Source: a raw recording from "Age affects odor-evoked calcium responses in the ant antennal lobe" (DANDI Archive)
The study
The authors image odour-evoked calcium signals in the antennal lobe of living clonal raider ants (Ooceraea biroi) about two weeks old (nurse-like) or two months old (forager-like), to ask whether odour coding differs with age. Ants received five general odorants, two alarm pheromones or paraffin oil solvent; odorants were at 3% or 48%.

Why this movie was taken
It is one of many recordings in that collection, not chosen for what it shows, and may be uneventful. A 61-day-old worker (clonal line B; ie1-DsRed, ObirOrco-QF2, 15xQUAS-GCaMP6s) is given 48% isopropanol, a general odorant, triggered from 2.4 to 7.4 s. GCaMP6s reports calcium in Orco-positive olfactory sensory axons in the glomeruli. Right antennal lobe; up is lateral, right is anterior, though the picture may be rotated or mirrored. Two-photon: top row, mean of 4 planes 25-70 µm deep; bottom row, 85-130 µm; glomeruli elsewhere are missed. Left: fluorescence, contrast set per row. Right: dF/F against the first 3 volumes (dark grey none, brighter a rise, black a fall). 40 volumes, 1.21 s apart, 0-47.18 s; 0.385 µm pixels. Planes are aligned in x and y only: depth shifts can cause flicker or lobe-wide mottling, and bleaching slow dimming.

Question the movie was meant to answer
Does fluorescence in the antennal lobe change around the isopropanol stimulus, and if so where, when and in which direction?

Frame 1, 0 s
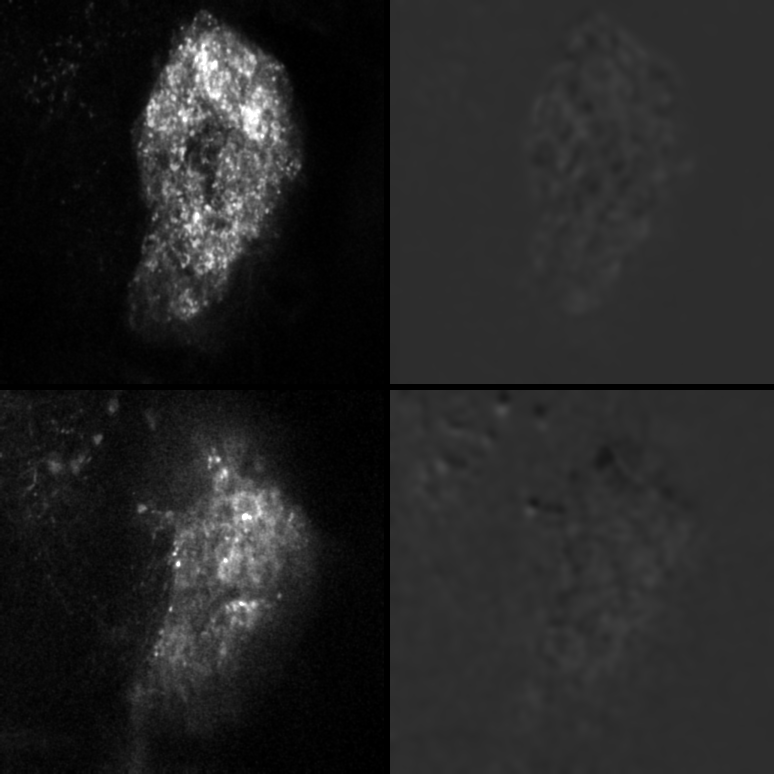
The right antennal lobe, the ant's first olfactory relay, is at rest before the odour arrives. Orco-positive olfactory sensory neurons have their cell bodies in the antenna and send axons into the lobe, where they end in glomeruli, each generally collecting axons that share a receptor. In insects, odour binding opens receptor-Orco channels, spikes travel down the axons, and calcium enters the terminals to drive transmitter release onto projection neurons and local interneurons. GCaMP6s reports that presynaptic calcium, so a few bright glomeruli would mean only a few receptor types detect isopropanol at this concentration, and a broad rise would mean many do.

Resting GCaMP6s already outlines the lobe: in the shallower planes, densely packed, granular axon terminals surround a dim central zone, probably a core with few labelled terminals. The deeper terminals look patchier and more blurred, partly from light scatter. Scattered spots and thin processes outside the lobe could be other labelled cells or autofluorescence.

No glomerulus stands out in dF/F, though this volume helps define the baseline, so that is expected. Paired dark and bright spots in the deep planes suggest slight tissue movement, not calcium activity.

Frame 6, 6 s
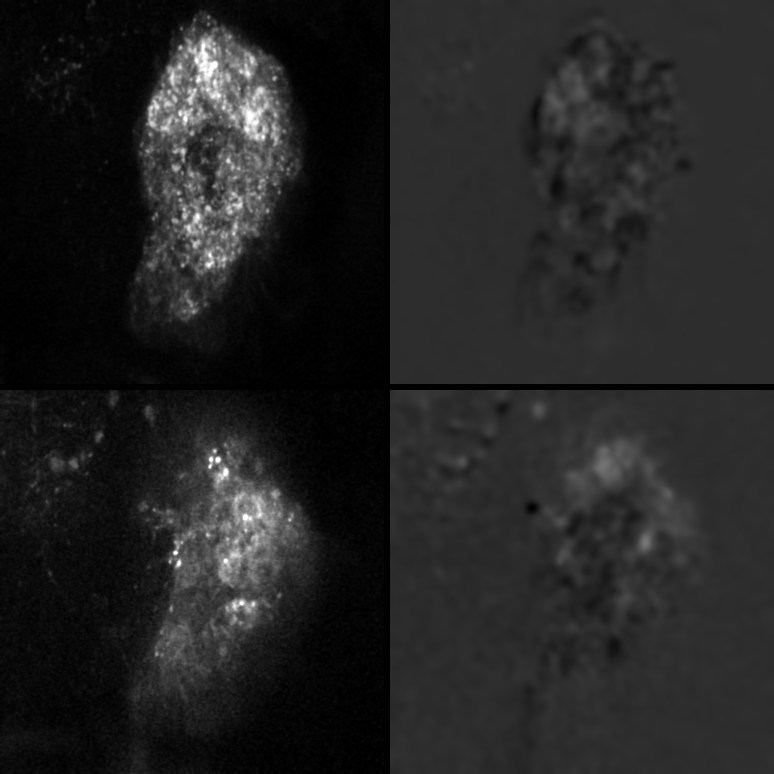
Isopropanol-sensitive axon terminals begin to take up calcium at about 6 s, while the odour is still being delivered. Between about 5 and 6 s a compact group just inside the anterior side of the deep lobe jumps from baseline to about 30% dF/F. In the same step the rise along the anterior margin strengthens, and the lateral-posterior part of the shallow lobe gains about 10% while the rest of that level stays flat. Such a local, simultaneous start at two depths fits calcium entering a limited set of receptor types' terminals, not lobe-wide excitation. The lag of 3-4 s after the trigger is probably mostly the time the odour takes to reach the antenna.

A patch at the lateral end of the deep lobe behaves differently. It is already up at about 2.4 s, too early compared with the other terminals, and climbs to about 26% by 5-6 s. Thin labelled processes on the posterior edge brighten over the same seconds, so tissue moving in depth is a likely cause. Because 2.4 s is part of the baseline, the patch also looks falsely dark before it. The granular texture shifts across the lobe too, so I would not read the scattered dark patches as inhibition. A real response should decay after the odour ends.

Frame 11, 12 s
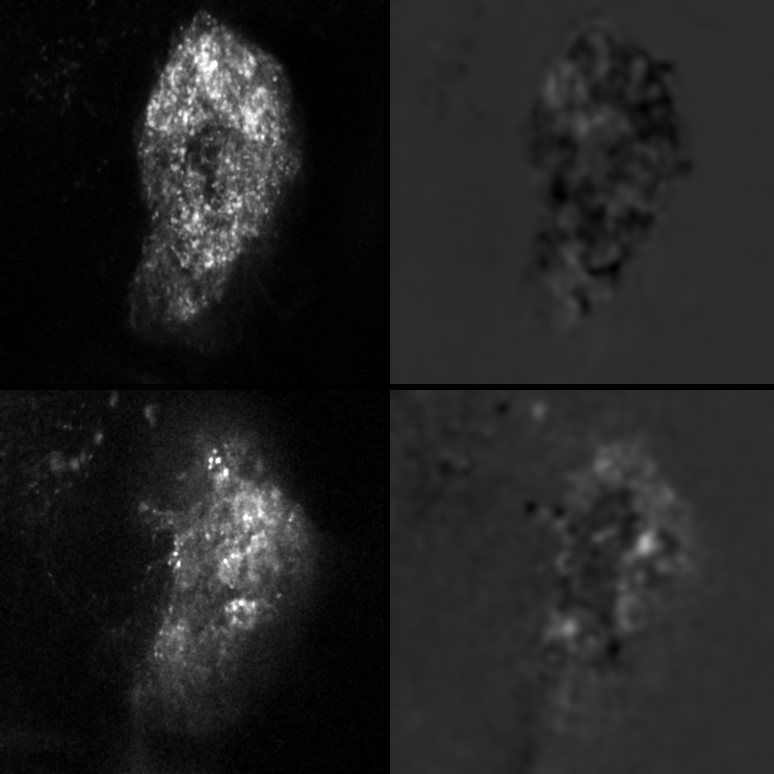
The odour response reaches its peak as the pulse ends, in terminals at several places. The compact anterior group in the deep lobe is strongest: it doubles to about 60% dF/F by 7 s, peaks near 70% at 8-10 s and has lost only about a fifth by 12 s. A rise this local and fast fits calcium entering one glomerulus, or part of one, whose receptor type detects isopropanol. Its persistence could reflect lingering odour, continued firing or slow calcium clearance. Around it, the anterior margin and a strip running toward the medial side rise more weakly, peaking near 10 s at about 20%, so several neighbouring glomeruli may be recruited.

A second spot, toward the posterior-medial side, emerges from about 8 s and holds near 36% from 10 to 12 s. This mostly post-odour rise is a delayed response or tissue that shifted into focus.

In the shallow lobe, the lateral-posterior terminals hold a diffuse rise of about 14% from 7 to 10 s, then fall back almost to baseline by 12 s. That rise and fall around the pulse fits a weaker calcium response. The rest of the shallow lobe darkens in patches, most on its anterior side, which bleaching plus a depth shift probably explains better than inhibition. The lateral patch weakens to about 18% without following the other terminals.

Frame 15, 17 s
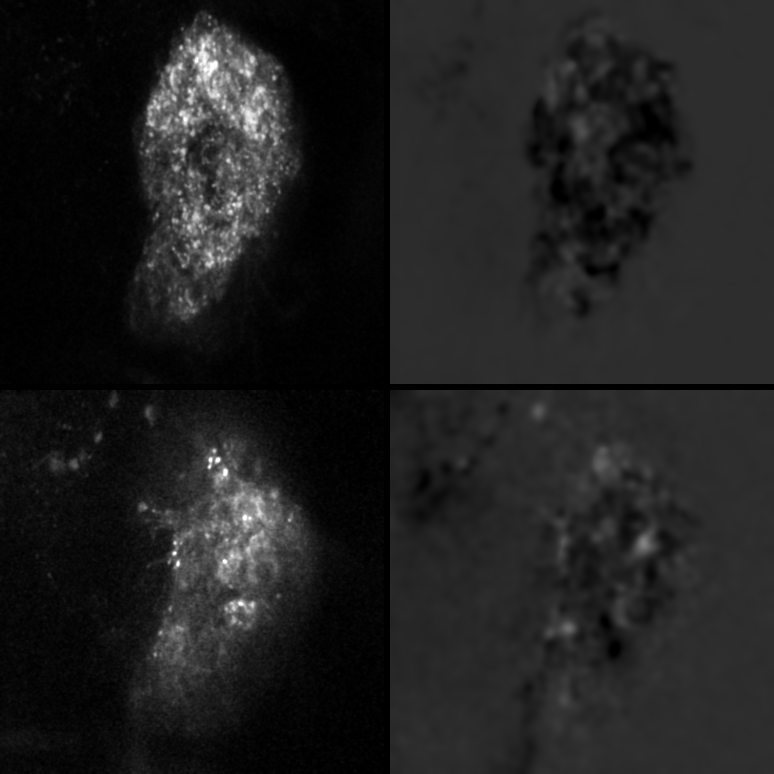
Calcium is falling in the deep axon terminals, as expected once the odour ends, but slowly and unevenly. The broad rise along the anterior margin fades first and is gone by 17 s. The compact anterior group drops from nearly 60% dF/F at 12 s to about 30%, less than half its peak, and the posterior-medial spot dims more slowly, to about 23%. The lateral patch becomes more compact and holds near 18% before a small dip at 17 s.

The anterior group takes about 8 s to halve, which probably exceeds what the indicator's own decay would add, so calcium itself is likely to be staying up in those terminals. Lingering isopropanol or continued firing could sustain it; in fly receptor-neuron axons, odour-evoked calcium often outlasts the stimulus (PMC5960692). A lasting focus shift is less likely, because the group decays smoothly while other structures jump.

The shallow lobe has lost its lateral-posterior rise and darkens further on both its posterior and anterior sides. Labelled structures outside the deep lobe lose more light over these seconds than the lobe does, which is too fast and too local for bleaching alone, and a bright strip appears briefly along its posterior edge. Drift with some bleaching therefore remains likelier than odour-evoked inhibition.

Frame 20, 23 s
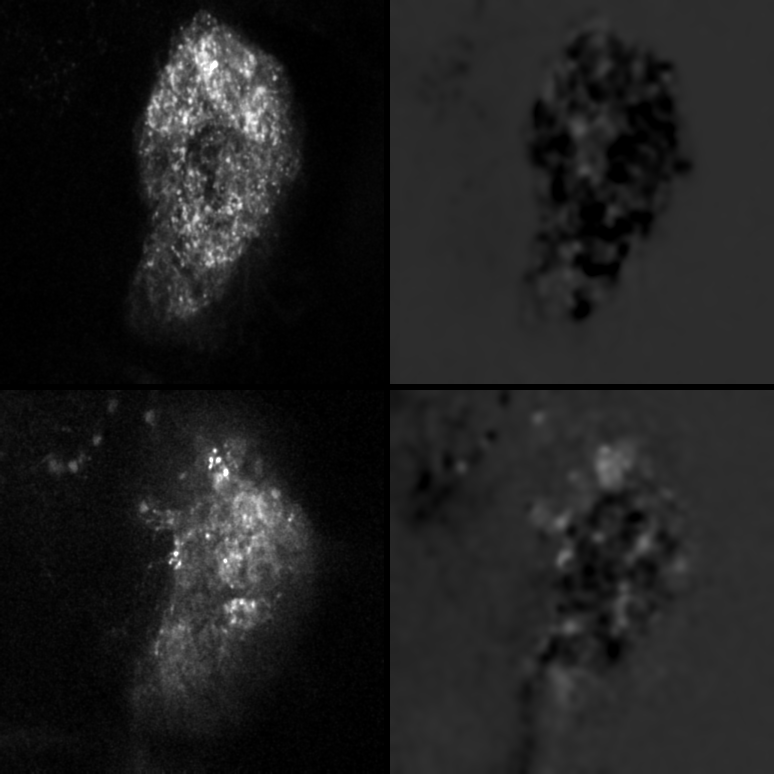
The compact anterior group of axon terminals is still clearing its odour-evoked calcium: by 23 s, about 15 s after its peak, it is down to about 20% dF/F, a little over a quarter of the peak. Because its neighbours have sunk below their starting level, it still stands out from them by about 27%. One rise near the pulse followed by a slow decay is what calcium entry and clearance in an isopropanol-sensitive glomerulus should look like, so this remains the best candidate response. The posterior-medial spot holds at 20-25% until about 22 s and then dims.

The lateral patch does the opposite: it brightens again from about 18 s, jumps to about 38% in a single volume near 21 s, then settles at about 25%, with no odour being delivered. Spontaneous firing could do this, but during that volume the deep lobe's granular texture departs most from its starting pattern, and labelled processes along the posterior edge brighten over the same seconds while most of the interior darkens. A depth shift bringing other tissue into focus is therefore likelier.

The shallow terminals darken further across nearly the whole lobe. A fall this broad, still growing long after the pulse, fits drift plus bleaching better than odour-evoked inhibition.

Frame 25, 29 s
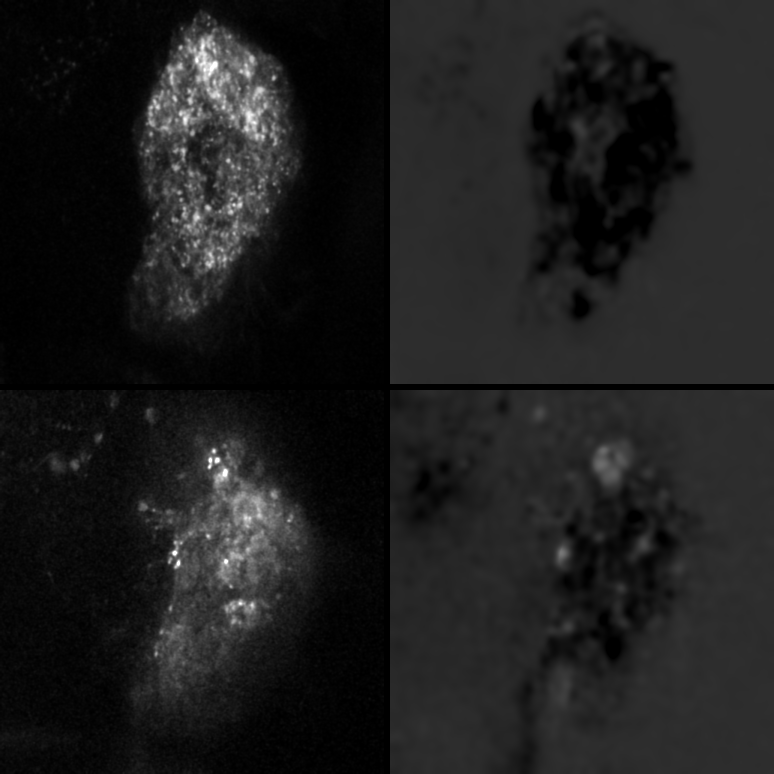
The axon terminals are finishing their response more than 20 s after the pulse: the compact anterior group slides from about 20% dF/F at 23-24 s to about 4% at 29 s. Its neighbours now lie about 16% below their starting level, so the group still stands out as a lighter area, and its calcium may not be fully back at rest. The posterior-medial spot also fades to near baseline, and no new group of terminals switches on.

The exception is the lateral patch, which stays raised and roughly steady near 20%, appearing as a compact, rounded area that could be a single glomerulus. Meanwhile, the upper processes along the posterior edge fade, although a lower spot there persists. Because these structures no longer change together, one shared depth shift explains the patch less neatly than I suggested at 23 s. Ongoing spontaneous firing could hold presynaptic calcium up, but so could this glomerulus now lying closer to focus; its steadiness without odour argues against a simple isopropanol response.

The shallow terminals and much of the deep interior keep darkening, slowly and without relation to the stimulus, consistent with continued bleaching and drift.

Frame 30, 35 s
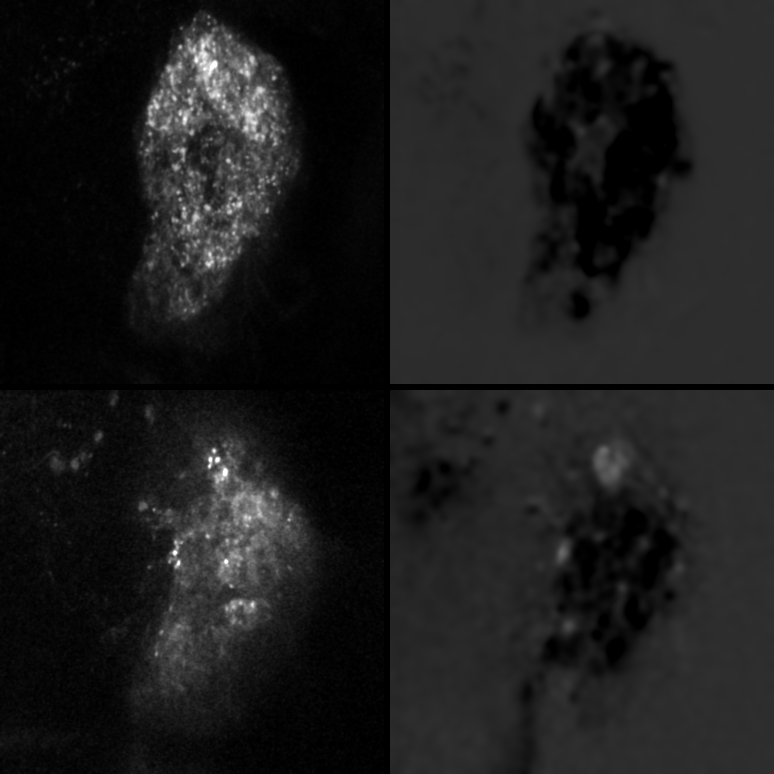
The deep axon terminals are settling after the odour: the compact anterior group crosses below its starting brightness at about 31 s and reaches about -11% by 35 s. It has not merged with its neighbours, which have fallen to about -22%, and it persists as a less dark island. Its calcium has probably returned near rest while bleaching or drift lowers the baseline, though a small residue of calcium could explain the remaining difference. Because adjacent terminals fall further, this is not evidence of inhibition following excitation in one glomerulus. A weak rise near the medial end of the deep lobe also fades.

The lateral patch remains raised, with only small fluctuations, nearly 28 s after the pulse. Bleaching alone would dim it like its neighbours, so something must offset that loss: sustained presynaptic calcium from ongoing firing, or a lasting focus shift. The small spot on the posterior edge also persists, which keeps the focus explanation open.

Darkening deepens gradually in the deep interior, especially anteriorly, and slightly in the shallow terminals. No new odour-like activation appears.

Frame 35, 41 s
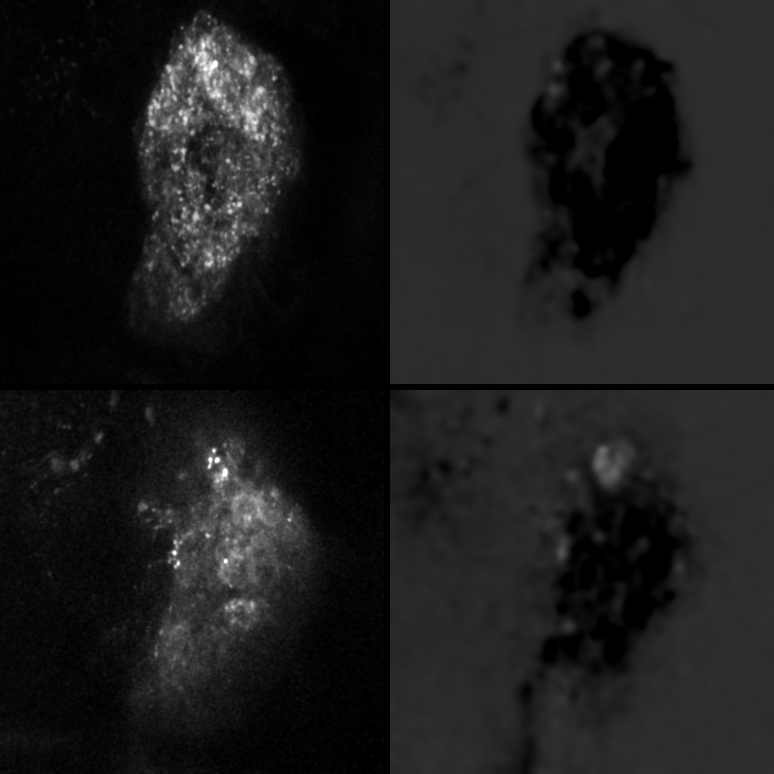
The axon terminals show no new odour-like response more than 30 s after the pulse; the compact anterior group persists only as a slightly less dark area among its darkened neighbours. What changes looks mostly like movement. From about 39 s, the labelled structures outside the deep lobe, on its posterior-lateral side, recover part of their lost signal, while the shallow terminals and deep interior darken slightly further. Bleaching cannot reverse, so the recovery suggests that a small depth shift has brought those structures partly back into focus. The spot on the posterior edge fades over the same period.

The lateral patch stays raised but takes part in this shift: it flickers up to about 24% dF/F near 39 s, as the outside structures start to recover, and is back at about 17% by 40-41 s. A glomerulus firing steadily need not change with tissue movement, so this coincidence keeps a focus effect at least as likely as sustained presynaptic calcium. The patch's timing still does not tie it to isopropanol.

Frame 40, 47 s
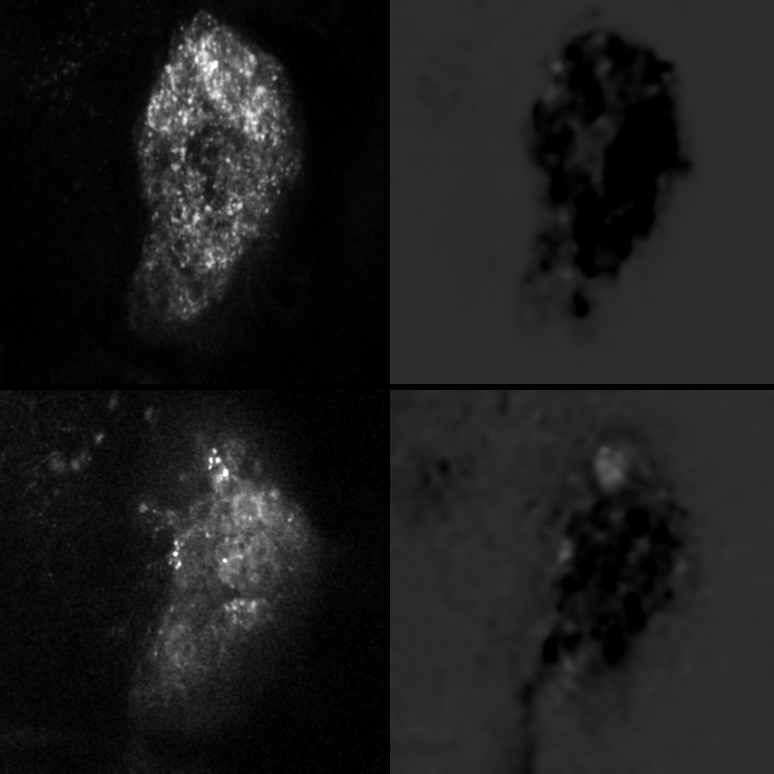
The axon terminals end the recording without any new odour-like response, nearly 40 s after the pulse. The lateral patch loses its signal from about 42 s, almost reaches baseline at 45-46 s, then largely recovers by 47 s. It dips just as labelled structures outside the deep lobe return to about four fifths of their starting brightness, and those dim slightly again as the patch comes back. The spot on the posterior edge weakens briefly too. Opposite changes in separate structures over the same seconds are what a small depth shift would produce, and bleaching cannot explain the gains, so the lateral patch probably owes much of its brightness to focus. The shallow terminals stay dark and almost unchanged.

Across the movie, the compact anterior group in the deep lobe is the best-supported isopropanol-evoked presynaptic calcium signal: it rose from about 6 s, peaked at 8-10 s and decayed over about 20 s. The shallow lateral-posterior terminals rose weakly over the same seconds. The widespread falls are not good evidence of inhibition, and a solvent pulse would still be needed to separate odour from air movement.

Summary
Orco-positive sensory neurons carry odour signals from the antenna to glomeruli in the antennal lobe, where calcium entry into their axon terminals drives transmitter release; GCaMP6s reports that calcium. At 0 s the terminals were at rest. At about 6 s, during the isopropanol pulse, a compact anterior group in the deep lobe rose to about 30% dF/F, together with the anterior margin and, more weakly, the shallow lateral-posterior terminals. The anterior group peaked near 70% at 8-10 s, halved by about 16 s, was near 20% at 23 s and crossed baseline at about 31 s, remaining less dark than its neighbours. The shallow rise, about 14% from 7 to 10 s, was gone by 13 s. A posterior-medial spot followed from about 8 s and faded by 29 s. A lateral patch behaved differently: it rose from 2.4 s, before the other terminals, rose again from 18 s without odour and stayed up until a dip at 45-46 s. Most other terminals darkened progressively, probably through bleaching and depth drift.

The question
Yes: fluorescence rises around the stimulus in a few places. The clearest is the compact anterior group of the deep lobe, absent at 0 s, up at 6 s, strong at 12 s and below baseline by 35 s. A weaker, briefer rise occurs in the shallow lateral-posterior terminals. In another recording of the same ant with the same odour, both places rise again from about 6 s; with ethylpyrazine the anterior group stays flat and a neighbouring, more lateral site responds instead. This supports an odour-specific response. The posterior-medial spot is a weaker candidate: it rises mostly after the pulse, and the repeat shows only a smaller, briefer rise there. The lateral patch is not reliably odour-evoked: it starts too early, is still raised at 47 s and stays flat in the repeat. The falls keep growing from 12 s into the last seconds and occur with both odours, so they are poor evidence of inhibition. No solvent trial was compared, and the baseline is only three volumes.

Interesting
1. The compact anterior group takes over 20 s to return to baseline. Lingering odour, prolonged receptor-neuron firing or slow calcium clearance could sustain it; in flies, receptor-neuron axon responses often outlast the odour (PMC5960692). I am fairly confident that the response is real, less so of its slow tail, because the same place decayed faster in the repeat. Solvent trials, measured odour delivery at the antenna and antennal recordings would test this.

2. The posterior-medial spot rises later than the anterior group. Receptor types may differ in sensitivity or kinetics, or presynaptic inhibition may delay some terminals; in flies, blocking GABA-A receptors enlarges some receptor-neuron terminal responses (PMC6581506). My confidence is low. Faster imaging, several concentrations and GABA receptor blockers could separate these explanations.

3. The lateral patch becomes rounded, glomerulus-sized and persistently raised without odour. It could be one glomerulus with high spontaneous activity, but it flickers and dips when tissue outside the lobe changes focus, so movement is the likelier cause. My confidence is low to moderate. Long odour-free recordings with depth correction and a calcium-insensitive reference in the same axons would test it; silencing the antennal nerve should abolish true activity.

